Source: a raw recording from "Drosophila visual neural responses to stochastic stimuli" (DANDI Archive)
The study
The authors alter ion channel expression in single cell types of the fly's motion-detection circuit and ask how the timing of excitatory and inhibitory inputs affects speed tuning. T4 (light edges) and T5 (dark edges) are direction-selective neurons.

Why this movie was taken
It is one of many recordings, from flies of several genotypes. By its label this female is a genetic control: it carries the slo (slowpoke potassium channel) overexpression transgene with no target cell type. T4 and T5 cells in the optic lobe of the living fly express GCaMP6f, brighter when calcium rises (two-photon, 930 nm). Left: fluorescence. Right: change from each pixel's 25th percentile in this clip (dF/F, black -28.5%, white +247.3%, dim pixels damped). The session included sine-wave gratings, but stimulus identity and times in this clip are not stored; stripes or uniform flicker are probably stray stimulus light. It covers 0-59.69 s, raw frames 1-780 of 12762, four averaged per frame (about 0.31 s), assuming 13 Hz. Scale and orientation are unknown. Stored frames appear motion-corrected, so black margins and jumps may remain; bleaching is uncorrected. The clip was not chosen for its content.

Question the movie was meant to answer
How do T4 and T5 cells respond to visual stimuli in a fly with the transgene but no targeted manipulation?

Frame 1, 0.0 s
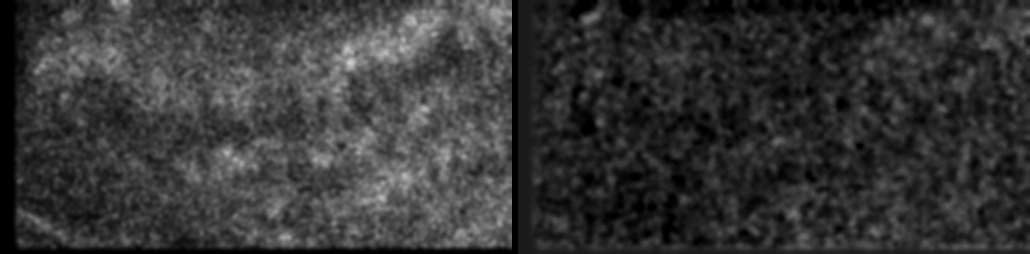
T4 and T5 cells are the fly's first strongly direction-selective neurons, and here their GCaMP6f reports calcium at rest. From other work, T4 dendrites in the medulla compare fast excitation with delayed or offset inhibition from neighbouring columns to detect moving light edges; T5 dendrites do the equivalent for dark edges in the lobula, using excitatory and inhibitory inputs from OFF-pathway neurons. Both send axons to the lobula plate, where four layers each collect terminals tuned to one cardinal direction. Depolarisation opens calcium channels, so a preferred stimulus should brighten the responding processes.

Slowpoke is a calcium-activated potassium channel that speeds repolarisation. Overexpressed in an input neuron, it could alter signal timing and hence speed tuning. This control carries the transgene with no target cell type, so its responses should show how the circuit behaves without that change.

At this moment the labelled neuropil glows dimly, with brighter oblique bands and patches separated by darker zones. These are probably dense T4/T5 arbors, perhaps lobula plate layers, though the plane cannot be identified with certainty. The dF/F map is low and speckled, with no layer or column clearly raised, so I see no coordinated response; small signals could be hidden in photon noise.

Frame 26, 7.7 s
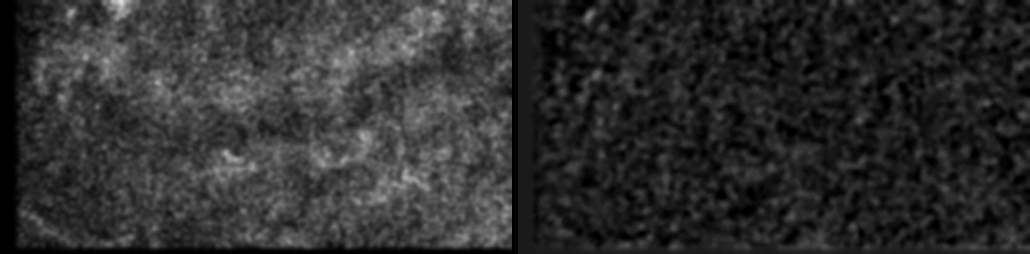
T4 and T5 processes at one end of the neuropil fire once, within the first second, and then all the arbors stay near resting calcium. At 0.3 s GCaMP6f in a compact corner of one band about doubles, and a fainter stretch of the same band brightens beside it. By 0.9 s most of that rise is gone, and by about 1.5 s the processes have settled. The size and the local onset point to a calcium rise, not bleaching or settling, and the drive was brief because nothing holds the signal up afterwards. A slower, field-wide dimming continues to 7.7 s; that part could be bleaching, a focal drift or calcium decline.

From about 1.5 to 7.7 s the dF/F map is fine speckle that reshuffles, with no layer or column staying raised. This quiet fits what is known from other work: T4 and T5 respond little to a static or uniform scene, because their inputs do not arrive in the sequence that favours depolarisation. Probably no effective motion reaches these columns after the first second. Without stimulus times, this stretch says nothing yet about the control's tuning.

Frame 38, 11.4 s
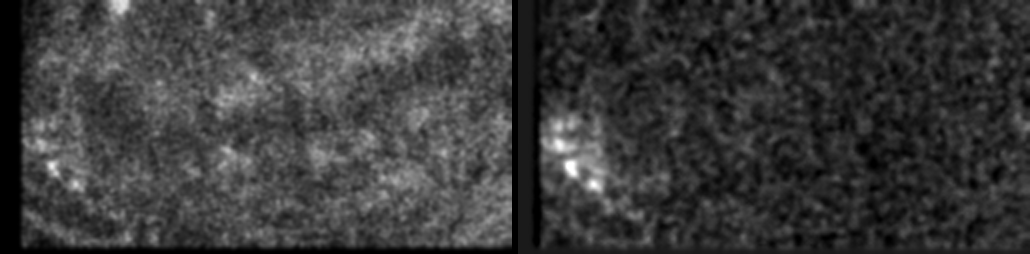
The quiet has ended: small groups of T4/T5 processes raise their calcium in turn in different parts of the neuropil. GCaMP6f brightens at 8.0 s and more strongly at 8.3 s in oblique patches of two bands in the far half. A central patch then stays moderately raised to 9.8 s. A few intense spots at the far end, in the same corner that fired in the first second, flash at 8.6 s and again at 9.5 s, and stay partly raised between and after the flashes until 11.1 s. At 11.4 s a separate cluster of puncta flares at the opposite end.

The strongest flashes last about half a second, consistent with brief depolarisation opening calcium channels, but the central patch and the corner hold a weaker signal for 1.5 to 3 s, so some columns are probably driven repeatedly. The puncta are probably boutons or dendritic segments of neighbouring columns. Because the array is retinotopic, local activation at changing sites suggests a patterned stimulus reaching different points in space.

The whole field also brightens by about a fifth at 8.0 s and stays up. Dim and bright tissue rise in proportion, so added stray light is unlikely; weak calcium throughout or a small focal change could do it. These control cells can clearly respond, so the preceding silence probably reflected weak drive.

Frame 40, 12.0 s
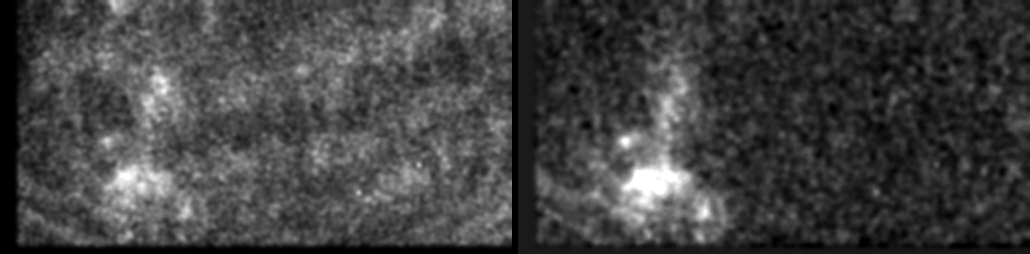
A wave of calcium activity is sweeping through neighbouring T4/T5 processes, recruiting more of them as it goes. The puncta lit at the neuropil's end at 11.4 s have largely faded by 11.7 s, when GCaMP6f brightens in a larger patch farther inward. By 12.0 s the strongest signal has moved farther inward again, and a narrow streak crosses the darker zone to a second bright patch in another band, while the far half of the neuropil stays quiet.

This orderly advance strengthens the idea of an edge or bar crossing visual space: retinotopic neighbours would depolarise in turn, each calcium rise decaying as the next begins. Recordings of other flies from the same study show a sweep in the same direction at this same moment, so a shared stimulus is much more likely than a spontaneous wave. The streak probably marks neurites running along the columnar axis, so that both bands respond at matching retinotopic positions, though I cannot tell whether these are layers or separate neuropils. The slight frame shift is too small to explain this displacement.

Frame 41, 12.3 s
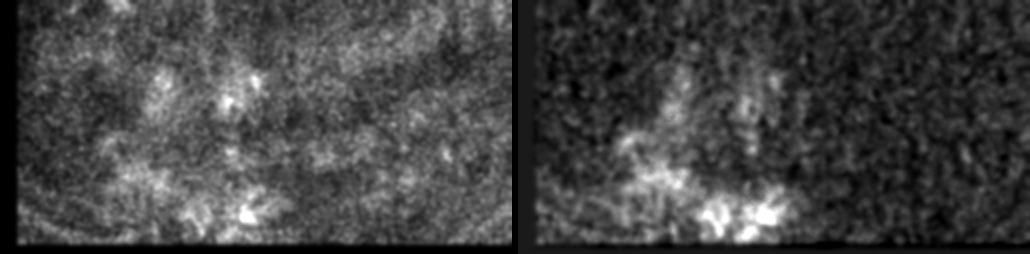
The calcium wave has moved on to the next set of T4/T5 processes, and it advances in step in both bands. Within about 0.3 s the large patch that dominated at 12.0 s has dimmed to a diffuse remnant, while GCaMP6f flares in compact clusters farther inward along the same band. In the second band a new pair of bright spots appears inward of the earlier patch, which is still visible but weaker. The far half of the neuropil remains quiet.

This parallel shift supports the idea that matching retinotopic positions in the two bands receive a common moving input, probably an edge or bar; a spontaneous wave would have to be coordinated across both. The trailing glow probably reflects calcium clearance and indicator decay more than continued drive. The earlier connecting streak has faded, with only a few puncta now between the new patches, so a continuous columnar neurite remains unproven. One sweep cannot show direction selectivity.

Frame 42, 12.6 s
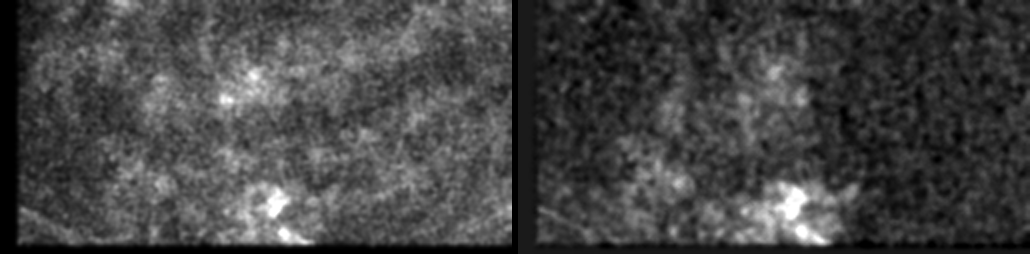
The calcium wave advances another step along the first band, recruiting fresh T4/T5 processes while those just behind it recover. The trailer of the two clusters bright at 12.3 s has largely faded, and GCaMP6f now peaks farther inward in one compact cluster, with a short bright process beside it at the edge of the imaged area. A decline this fast over about 0.3 s suggests that drive to each column is brief and ends once the stimulus passes, with calcium clearance and GCaMP6f's own decay setting the fading tail.

The second band takes part more weakly and does not step on with it. Its pair of spots is still lit, about 55% above baseline against roughly 200% at the leading cluster, and only slightly down from 12.3 s. These spots rose by more than half over their level at 12.0 s, so they are a real calcium response and not just dense, bright arbor. Perhaps the two bands hold processes with different tuning or drive. The far half remains quiet, as a localised moving edge or bar would predict.

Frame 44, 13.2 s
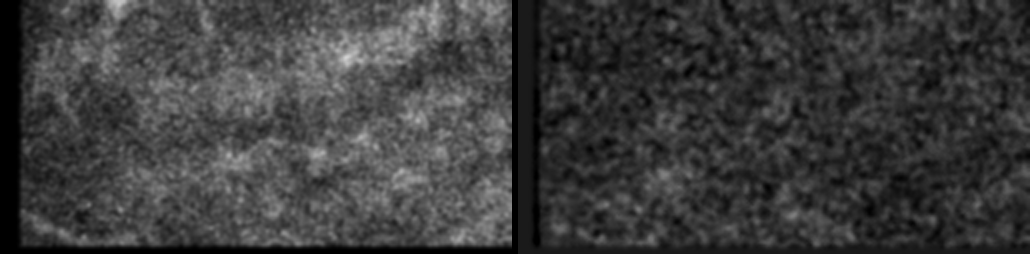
The sweep has ended: T4/T5 processes are returning to resting calcium, and no further group is recruited. By 12.9 s the leading cluster has shrunk to a dim GCaMP6f remnant in the same place, with a weaker spot at the border; by 13.2 s the dF/F map is almost back to speckle. The rapid loss suggests that depolarisation stopped soon after 12.6 s, leaving calcium clearance and indicator decay. A small shift in tissue or focal plane could exaggerate it.

The far half never joined. The active path had reached the border of the imaged area, so the following columns probably lay outside it; in recordings of other flies the sweep at this time runs on across the field. The stimulus may instead have ended or left these cells' receptive fields.

The second band's bright pair fades over the same two steps, back to its level before the sweep, as expected if calcium there also falls once the stimulus has passed. The bright patch farther along that band is not raised in dF/F, so it does not indicate a new response.

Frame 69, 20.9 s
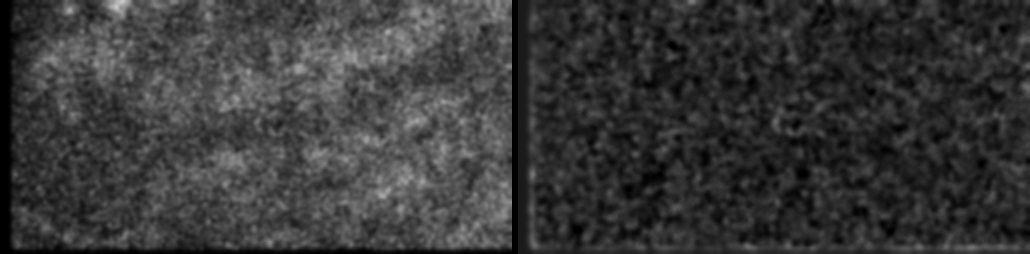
T4 and T5 processes have gone back to rest and stay there. The last diffuse GCaMP6f remnants of the sweep are gone by 14.5 s, and the dF/F map then shows only reshuffling speckle to 20.9 s, with no layer or cluster raised at any moment. The swept cells therefore show no lasting plateau and no second wave follows, consistent with drive that ended near 12.6 s and was followed by calcium clearance.

The resting arbors keep their oblique bands, and several bright spots in them persist without raised dF/F. They probably reflect dense neurites or more indicator, not activity. The field as a whole is still a little brighter than before 8 s and drifts slowly down, so resting calcium or focus has not quite returned to that level. Bright lines along the image border come from motion correction.

A brief response in the first second, about seven quiet seconds, five active ones and now nearly eight quiet again would fit stimulus presentations between pauses.

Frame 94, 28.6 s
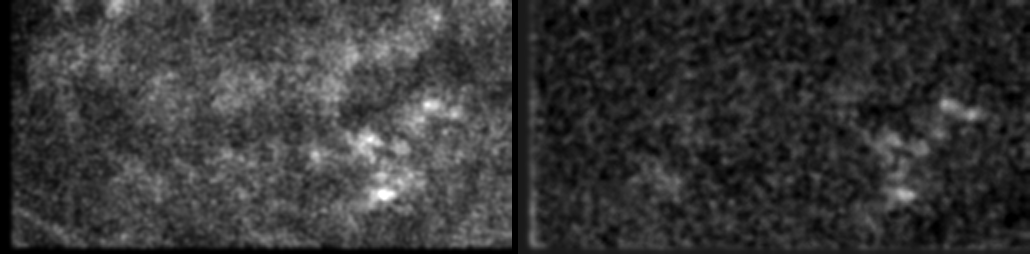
T4 and T5 processes carry a second sweep inward from the same end, and then answer in separate local groups. After quiet to 23.1 s, GCaMP6f lights two clusters at one end of the neuropil at 23.4 s. New processes farther along take over at 23.7, 24.0 and 24.3 s, and at 24.6 s a compact group at the imaged border, roughly midway along, gives one of the strongest responses so far. It halves within about 0.5 s, and only a faint trace is left by 25.5 s. The heading and pace match the wave at 11.4–12.6 s, about 12 s earlier, and the path overlaps it, so the same retinotopic columns are probably driven again by a repeated edge or bar. Other flies show a sweep with this heading at the same time, which favours a stimulus over a spontaneous wave. The adjacent band joins only weakly.

A faint patch near the starting end follows at 25.5–26.8 s. Another forms in the far half from 26.2 s and, after 28.0 s, becomes a scatter of puncta that is clear by 28.6 s across more than one band. These have no orderly path, so a different stimulus direction or weaker drive is possible.

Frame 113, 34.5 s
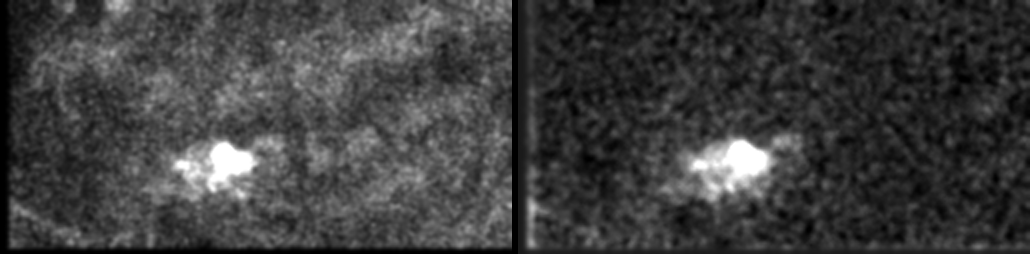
T4 and T5 processes recover, stay quiet for about three and a half seconds, then begin one of the strongest responses of the clip. The puncta active at 28.6 s hold their GCaMP6f signal to 29.2 s and are almost gone by 29.5 s, so their drive lasted about a second. After rest from 29.8 to 33.2 s, apart from faint flickers, a single punctum in the far half flashes at 33.8 s. At 34.2 s a bright cluster lights nearer the middle, and by 34.5 s an intense group has lit next to it on the side of the nearer end, while the first cluster's rear part fades.

Activity is therefore travelling toward the nearer end, opposite to the two earlier sweeps. The dimmer, lumpy fringe on that side is probably its leading edge, where the next columns start to depolarise and open calcium channels. The active processes lie in a strip beside the one used by the inward sweeps, and those here were almost silent then. That suggests terminals preferring the opposite direction; in other flies, adjacent lobula plate layers 1 and 2 prefer opposite horizontal directions [PMC5582866]. An edge or bar fits. The display saturates, hiding the true peak.

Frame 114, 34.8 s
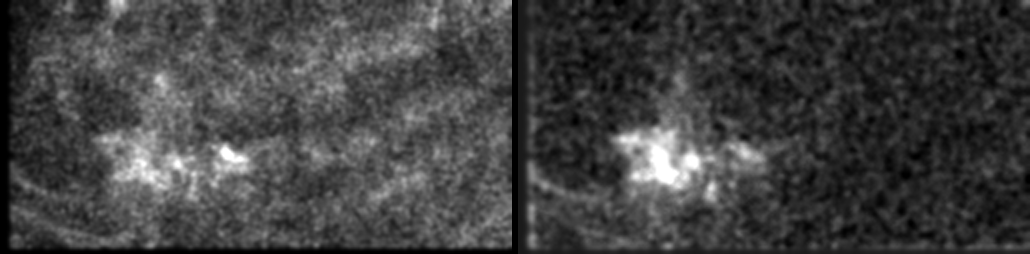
T4 and T5 activity spreads to the adjoining processes while the cells that dominated at 34.5 s quickly recover. GCaMP6f now peaks in a broad, lumpy group toward the nearer end of the neuropil. The former peak has shrunk to a smaller, still bright remnant in place, so tissue displacement alone cannot explain the shift. One punctum between them stays bright at both moments, as expected if neighbouring columns are driven in overlapping sequence.

The step took about 0.3 s, so depolarisation at the first site must have been brief, with calcium falling soon after.

A faint extension reaches toward a spot in the adjacent band, resembling the streak at 12.0 s, and may be neurites along the columnar axis. A moving edge or small feature fits; spontaneous spread is less likely, because other flies show a sweep with this heading at about the same time.

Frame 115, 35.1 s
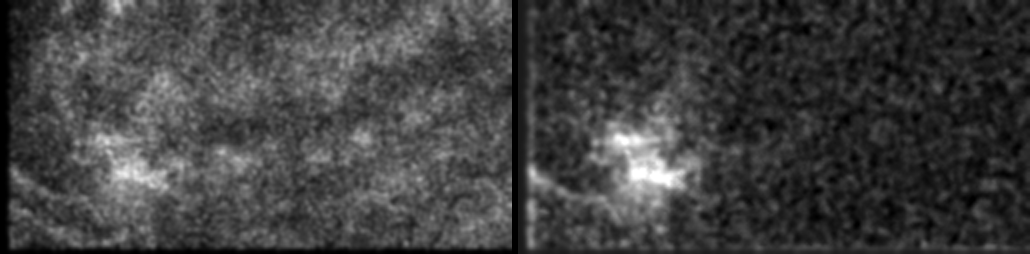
The wave of activity takes another step along the band, so new T4/T5 processes toward the nearer end take over while those behind them recover. The remnant at the 34.5 s site and the punctum that bridged the two groups have both dropped to near baseline. GCaMP6f now peaks in two clusters, including a short process that was only moderately raised at 34.8 s and is now among the brightest. That supports reading the fringe as a leading edge: these columns were starting to depolarise before the main group declined.

Four successive positions about 0.3 s apart, from 34.2 s on and all in one direction, make a convincing sweep. Anatomical landmarks stay nearly in place, so tissue movement is an unlikely cause. Its pace is close to that of the inward sweeps near 12 and 24 s, but its heading is opposite, so probably an edge or bar now crosses the same part of visual space the other way.

The faint extension toward the adjacent band has largely faded, so there is little sign that its processes are being recruited in step.

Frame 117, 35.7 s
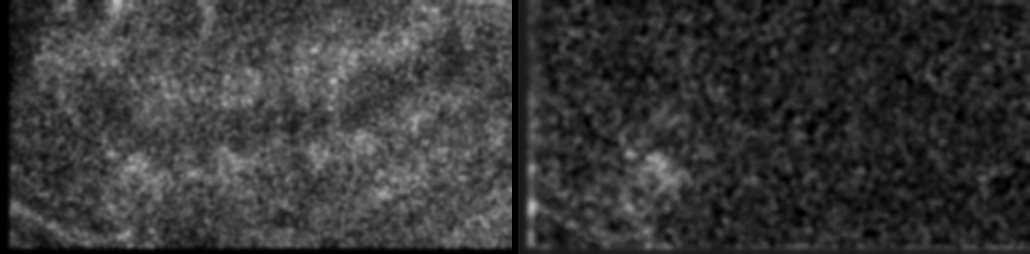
The sweep stops here, and the T4/T5 processes it last recruited relax toward resting calcium. By 35.4 s both clusters that led at 35.1 s have dimmed sharply in place, and by 35.7 s GCaMP6f holds only a moderate signal at the site of the stronger one, a little under half its peak. No new group lights farther along the band, so the input probably ended, left these receptive fields, or passed to columns outside the imaged plane. Much of the fall takes about 0.3 s, suggesting that depolarisation stopped near 35.1 s, followed by calcium clearance and indicator decay.

The sweep at 12 s had almost died away within about 0.6 s, so this tail is slower: probably more calcium entered these processes, or weak drive persists after the stimulus passes.

A thin process near the active clusters, raised in dF/F at 35.1 s, also fades. It may be a neurite whose calcium has fallen, but a slight focal shift could hide it and exaggerate the decline elsewhere.

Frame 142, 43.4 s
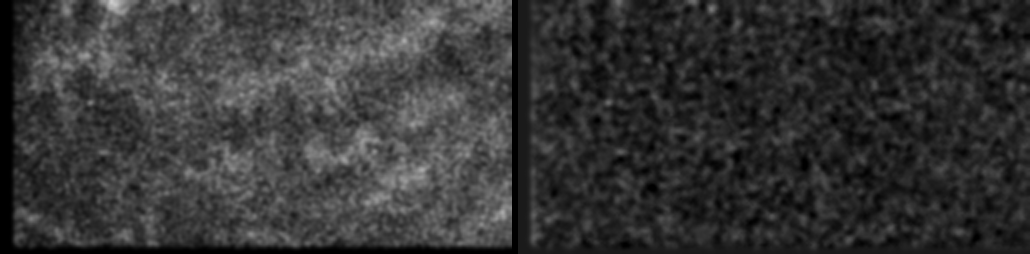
T4 and T5 processes complete their recovery from the third sweep and then stay at resting calcium. The signal at the last recruited site declines over about 1.5 s in all and is barely above noise by 36.9 s; from 38.2 to 43.4 s no layer or cluster holds a raised GCaMP6f signal. The recruited columns therefore show a slow tail but no sustained response, as expected if their drive ended near 35 s and calcium was then cleared.

The oblique bands of resting arbors remain, so the cells are still in view and the quiet probably reflects absent or ineffective input. Sweeps began at 11.4, 23.4 and about 34 s, some 11–12 s apart, with quiet before each one, so this lull fits a repeating stimulus cycle in which these columns are driven only when motion crosses them.

The thin process near the sweep stays visible in raw fluorescence after its dF/F has gone, so its earlier change may owe more to small tissue movements than to calcium.

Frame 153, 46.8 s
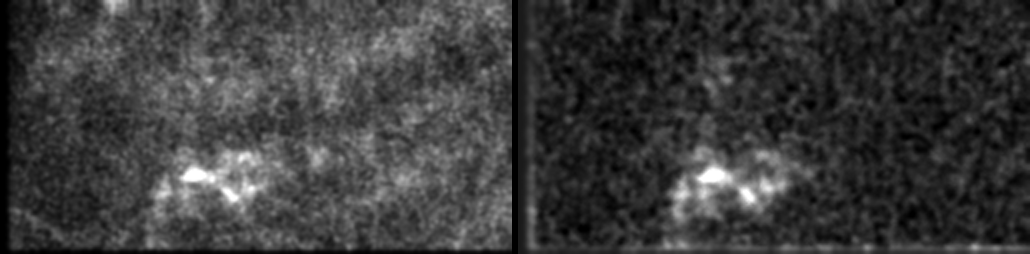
T4 and T5 processes leave rest and start a fourth sweep, again toward the nearer end. The arbors stay at resting calcium through 45.8 s. At 46.2 s GCaMP6f rises weakly in a diffuse patch in the far half, with a fainter one in the adjacent band. By 46.5 s an intense cluster has lit near the middle, with a faint patch across the darker zone. By 46.8 s that cluster has dropped by more than half, and a lumpy group of puncta has lit farther toward the nearer end. These are probably boutons or dendrites of neighbouring columns depolarising in turn.

Three positions in 0.6 s, all in one direction, repeat the strip, heading and pace of the sweep at 34.2–35.1 s, so the same columns are probably crossed again by an edge or bar. They were nearly silent in the two inward sweeps, which supports opposite direction preference in neighbouring strips. The faint patches across the darker zone again suggest that matching retinotopic positions in both bands are driven together, but unequally.

Sweeps have now begun at 11.4, 23.4, about 34 and about 46 s, and other flies show sweeps at these times, so a stimulus cycle is likely.

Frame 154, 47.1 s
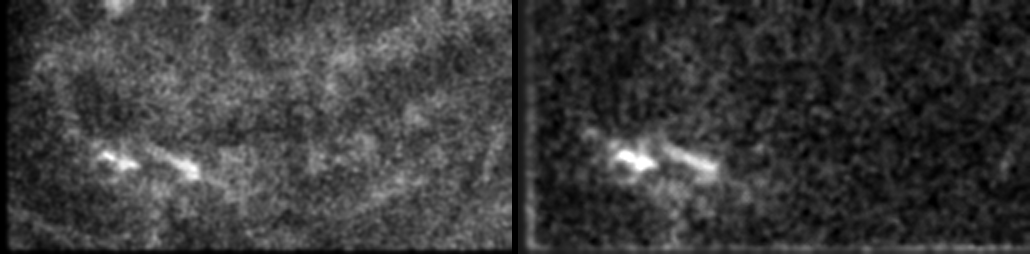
The activity advances toward the nearer end of the neuropil, as fresh T4/T5 processes take over from most of those active at 46.8 s. GCaMP6f now peaks in a compact pair of puncta that was near baseline 0.3 s ago, and in a slender process behind it whose trailing end lies at or beside the former peak. That overlap suggests either lingering calcium in the first cells or a neurite reaching into the next columns. The rearmost puncta have dropped almost to rest, so their depolarisation was brief.

This step repeats the direction and roughly the pace of the third sweep, which favours a recurring moving edge or bar over unrelated bursts. The faint patch across the darker zone has gone, so the adjacent band is not following in step. Fine resting structure also changes, so a slight focal shift may add to the local differences, but not readily produce so large a displacement of activity.

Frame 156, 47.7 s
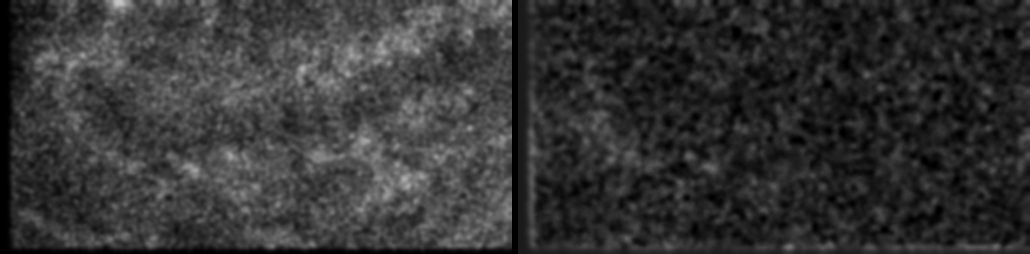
The fourth sweep takes one last, weak step and then ends, as the T4/T5 processes it recruited return almost to resting calcium. By 47.4 s the pair of puncta that led at 47.1 s has dimmed in place, while GCaMP6f rises moderately in processes just beyond it toward the nearer end, where there was only a faint spot before. These columns probably received the tail of the same moving input, or lie partly outside the imaged plane. By 47.7 s only a faint haze remains, and no further group lights.

The slender process also loses most of its signal within 0.3 s, but its trailing end stays brightest, so its fading does not follow the wave's direction. A weak spot persists there in raw fluorescence and may be resting structure.

This sweep collapses within about 0.6 s, as the first two nearly did; only the third left a tail of about 1.5 s. That is consistent with brief drive followed by calcium clearance. Resting landmarks change by 47.7 s, so a focal shift may exaggerate the final drop.

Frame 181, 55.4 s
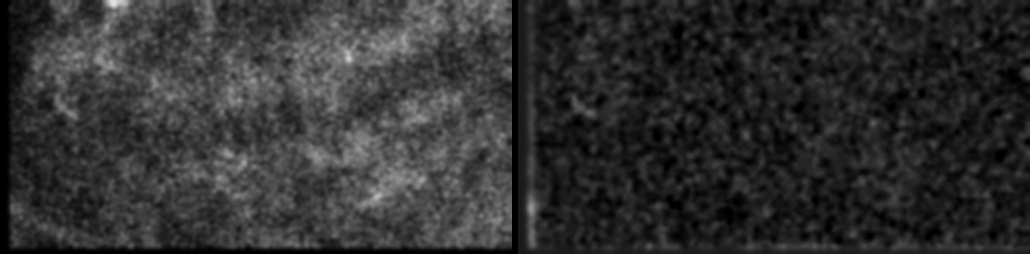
T4 and T5 processes finish recovering from the fourth sweep, and small groups then hold weak calcium rises in fixed places, with no strong cluster or orderly wave. The haze left at 47.7 s is nearly gone by 48.9 s. A GCaMP6f patch in the far half is raised by about 40–70% from 49.2 to 52.3 s, and one nearer the other end joins at 50.2–51.1 s. From 52.3 s patches appear in two bands nearer that end and weaken by about 54 s. All stand clear of the resting fluctuation of these places.

The first two patches lie where weak activity followed the second sweep, at 25.5–28 s, so the same columns may be driven again, below the strength of a preferred stimulus. Lasting one to three seconds, they suggest continuing or repeated weak drive. Fine resting structure changes over the same period, so slight focal movement may contribute.

At 55.4 s a short hooked process stands out briefly in both raw fluorescence and dF/F. Without neighbouring columns joining in, it is probably a neurite moving into the plane, though a local calcium rise is possible.

The absence of a further sweep is compatible with the 11–12 s spacing of the earlier ones.

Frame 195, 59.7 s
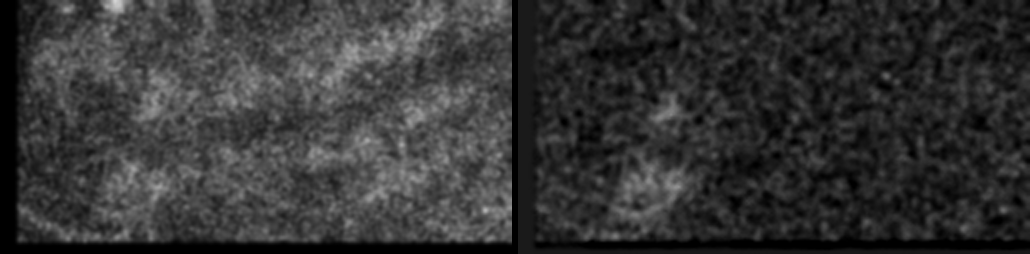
T4 and T5 processes at one end of the neuropil settle into a weaker but longer calcium rise, held in two neighbouring bands. The hooked process has gone by 56.0 s, which fits a neurite passing through the plane. At 56.6–56.9 s GCaMP6f rises faintly in scattered patches, and the whole field brightens a little, as it did at 8.0 s. From 57.5 s one broad patch builds, joined by a compact one across the darker zone by 58.2 s. Both stay in place to 59.7 s, the compact one weakening slightly after 59.1 s, while the far half stays quiet apart from faint early patches.

Persistence for about 1.5–2 s, far outlasting the brief steps of the sweeps, suggests continuing or repeated drive to the same columns, perhaps from a slower or flickering stimulus, or from motion in a direction these processes do not prefer. The pairing again suggests matched retinotopic input. The tissue also shifts slightly near the onset, so brighter neurites entering the plane could contribute, though several other flies also become more active at about this time.

The timing suits the 11–12 s spacing of the sweeps, but this response does not travel, and without stimulus times the clip cannot measure direction or speed tuning.

